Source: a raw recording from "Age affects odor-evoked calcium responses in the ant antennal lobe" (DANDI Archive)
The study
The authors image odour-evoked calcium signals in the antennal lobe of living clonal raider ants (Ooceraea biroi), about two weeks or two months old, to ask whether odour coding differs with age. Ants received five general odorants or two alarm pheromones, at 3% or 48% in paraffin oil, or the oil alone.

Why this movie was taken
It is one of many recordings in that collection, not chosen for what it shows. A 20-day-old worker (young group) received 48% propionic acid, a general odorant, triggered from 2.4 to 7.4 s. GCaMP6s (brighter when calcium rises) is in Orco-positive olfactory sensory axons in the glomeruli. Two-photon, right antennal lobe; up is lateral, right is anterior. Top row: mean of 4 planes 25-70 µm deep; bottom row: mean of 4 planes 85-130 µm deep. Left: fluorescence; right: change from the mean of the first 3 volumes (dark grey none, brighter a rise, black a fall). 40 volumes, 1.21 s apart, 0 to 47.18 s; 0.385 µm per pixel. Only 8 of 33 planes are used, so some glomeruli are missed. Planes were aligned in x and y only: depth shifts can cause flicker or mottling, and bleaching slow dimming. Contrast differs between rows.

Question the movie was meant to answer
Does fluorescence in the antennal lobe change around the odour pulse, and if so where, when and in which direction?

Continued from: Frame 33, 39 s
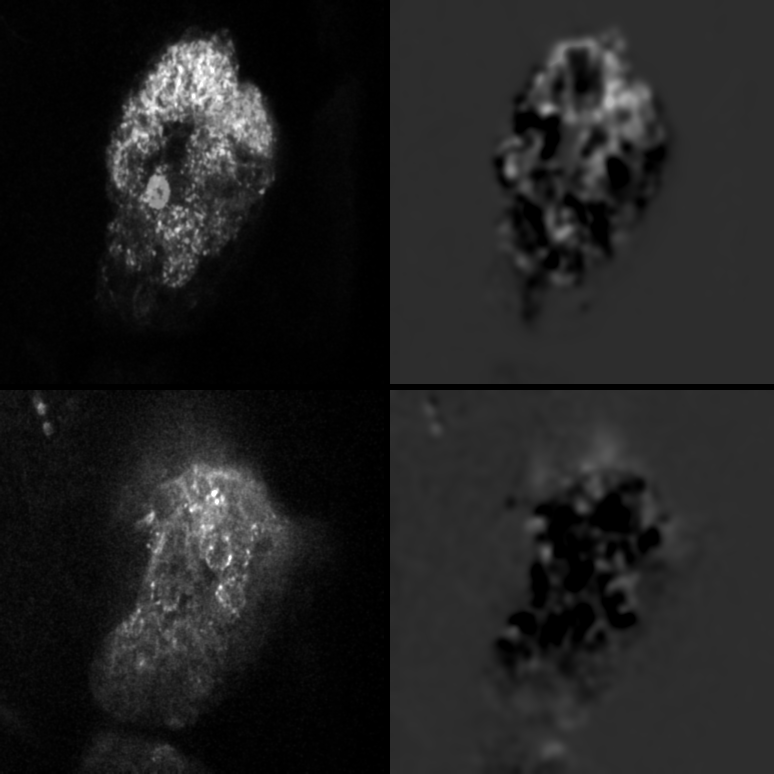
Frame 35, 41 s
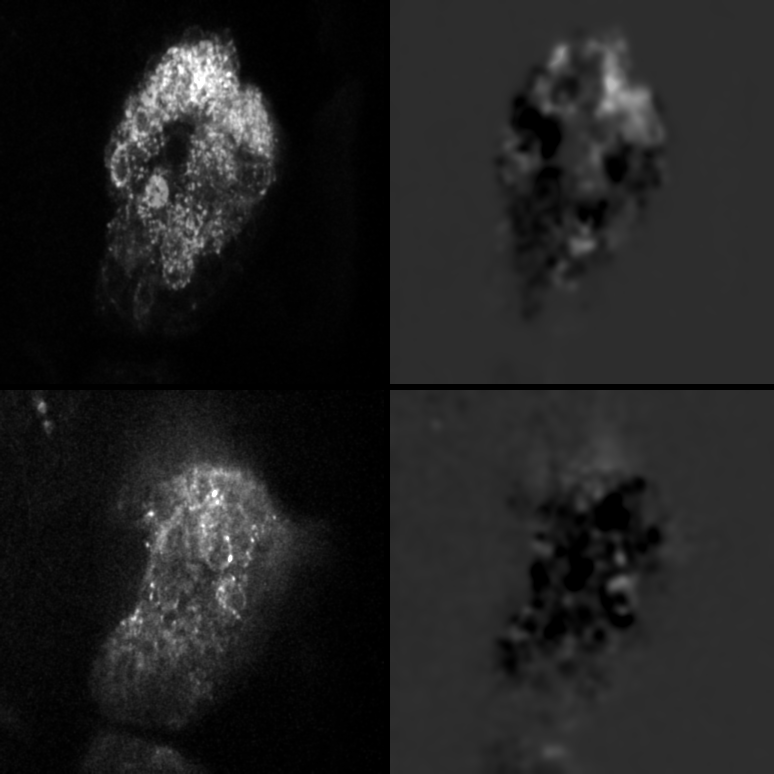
The antennal lobe relaxes over two volumes from its largest swing, and its sensory axons regain the earlier pattern without a new calcium response. Most of the shallow recovery comes by 40 s. The posterior glomerulus reopens its rim as the curved rise beside it fades, and by 41 s the medial rises have shrunk to a small patch.

The lateral-anterior shallow rise becomes continuous again, its dark core shrinking, and returns to about 50%. The deep anterior glomerulus regains only a small crescent and stays dimmer overall than at rest. Their prompt return as the lobe moves back shows that the 39 s changes were displacement, not firing.

The return is incomplete: the rise in the spots beyond the posterior-lateral edge fades by 40 s, but tissue medial to the lobe stays raised. The elongated posterior-lateral fall persists through the whole swing, while the medial axons are now nearly back to their resting brightness. Rocking alone cannot explain this steady recovery. It resembles that in a second propionic acid recording from this ant, so slowly returning resting calcium is plausible, with a small depth offset possibly adding to what remains.

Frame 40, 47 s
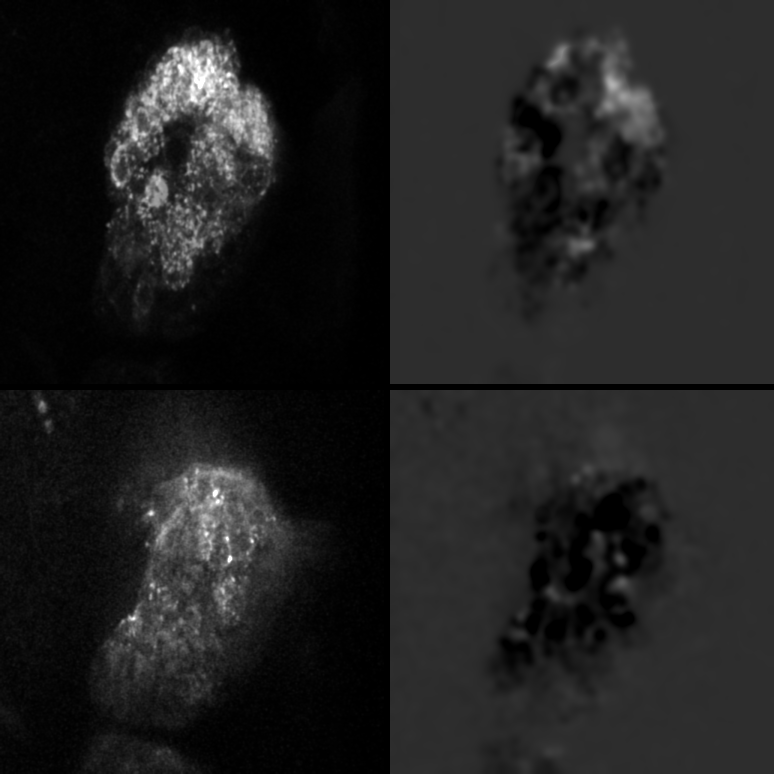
The antennal lobe makes one brief swing and then smaller adjustments, ending the recording with much of its fine shallow anatomy restored but a changed pattern of brightness. At 42 s the medial axons split into neighbouring rises and falls and the posterior rim blurs; both largely revert by 44 s. A bright spot outside the lobe then leaves a paired fall and rise, strongest at 45 s and nearly gone by 47 s, showing that surrounding tissue moves too.

The rounded anterior fall softens into a weak ring by 46-47 s, completing a gradual recovery, and the medial axons are back near rest. The lateral-anterior rise remains about 40% above rest, an anterior-lateral patch that had dimmed by 30% is now about 24% above, and the posterior-lateral and deep falls remain near 20%. Fall followed by overshoot suggests slow rebound, though what drives it is a guess; bleaching may account for much of the deep loss.

Overall, propionic acid probably changes calcium in these axons. The posterior rise from about 6 s is the best-supported response, and it, the shallow falls and the late shallow rises all recur in a second propionic acid recording from this ant. A repeatable odour-provoked displacement is not excluded, and responses could still lie in unshown planes or in Orco-negative axons.

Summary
Olfactory sensory neurons in the ant's antenna send axons into the antennal lobe, where axons sharing a receptor generally meet in one glomerulus. GCaMP6s in the Orco-positive axons reports calcium entering their terminals, the lobe's input. At rest (0 s) these axons outline or fill individual glomeruli.

During propionic acid delivery (2.4-7.4 s), the lobe moved at 4 s and largely resettled by 5 s. A small shallow posterior patch then brightened from about 6 s, peaked nearly 70% above rest at 10 s, and faded to about 10% by 25 s. Patchy falls began at 6 s and lowered the shallow lobe by about 20% at 17 s; most shallow terminals then recovered by about 40 s. From 12 s a deep anterior glomerulus brightened, and the lateral-anterior shallow lobe rose to about 50% by 27 s and stayed high.

The lobe jumped at 27 s and rocked between about 31 and 42 s, redrawing many glomeruli within single volumes. These fast movements share one pattern, which the slow changes from 10 s onward do not. At 47 s much of the shallow anatomy was restored, but the brightness pattern was not.

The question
Yes: fluorescence changes around the odour pulse, in both directions, and part of this is probably a response to propionic acid. The clearest is the small shallow posterior rise, from about 6 s, during the pulse, to its peak at 10 s. The 4 s movement darkened the same patch, so that kind of displacement does not explain it. Falls in the medial axons and many glomeruli began during delivery and were deepest 10-15 s after it; the late rises followed. In a second propionic acid recording from this ant, the posterior rise, the shallow falls and the late rises recur in the same places at similar times, but not in its alarm-pheromone recording. In two other ants, propionic acid also preceded a lobe-wide fall with partial recovery. Bleaching cannot produce the shallow recovery, although it may explain much of the deep dimming. Lower tonic firing, inhibition of the terminals with later rebound, and acid acting on the sensor remain possible causes of the slow changes, as does a displacement that the odour provokes repeatably. No oil-only recording was compared, and unshown planes could hold other responses.

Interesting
1. Sensory terminals outline some glomeruli, whereas one medial glomerulus is filled compactly and stays bright. This could reflect different axon arbors, sensor levels or resting calcium. I am confident of the contrast within these planes, but not its cause. A calcium-insensitive label in the same axons, with high-resolution stacks and synaptic staining, would test it.

2. The lobe moves in bouts without odour, jumping at 27 s and rocking from about 31 s. Muscle contraction or haemolymph pulses could drive this. Movement is likely; its source is a guess. Faster imaging with a reference label, while recording muscle and heart activity, would test it.

3. Rounded tissue medial to the lobe shows a ring-like bright structure at 27 s. It could be part of the left antennal lobe, which would also carry labelled axons. I am unsure, and if so, its brightening alone is weaker proof of movement than I claimed. A wider stack and tracing axons from each antenna would identify it.

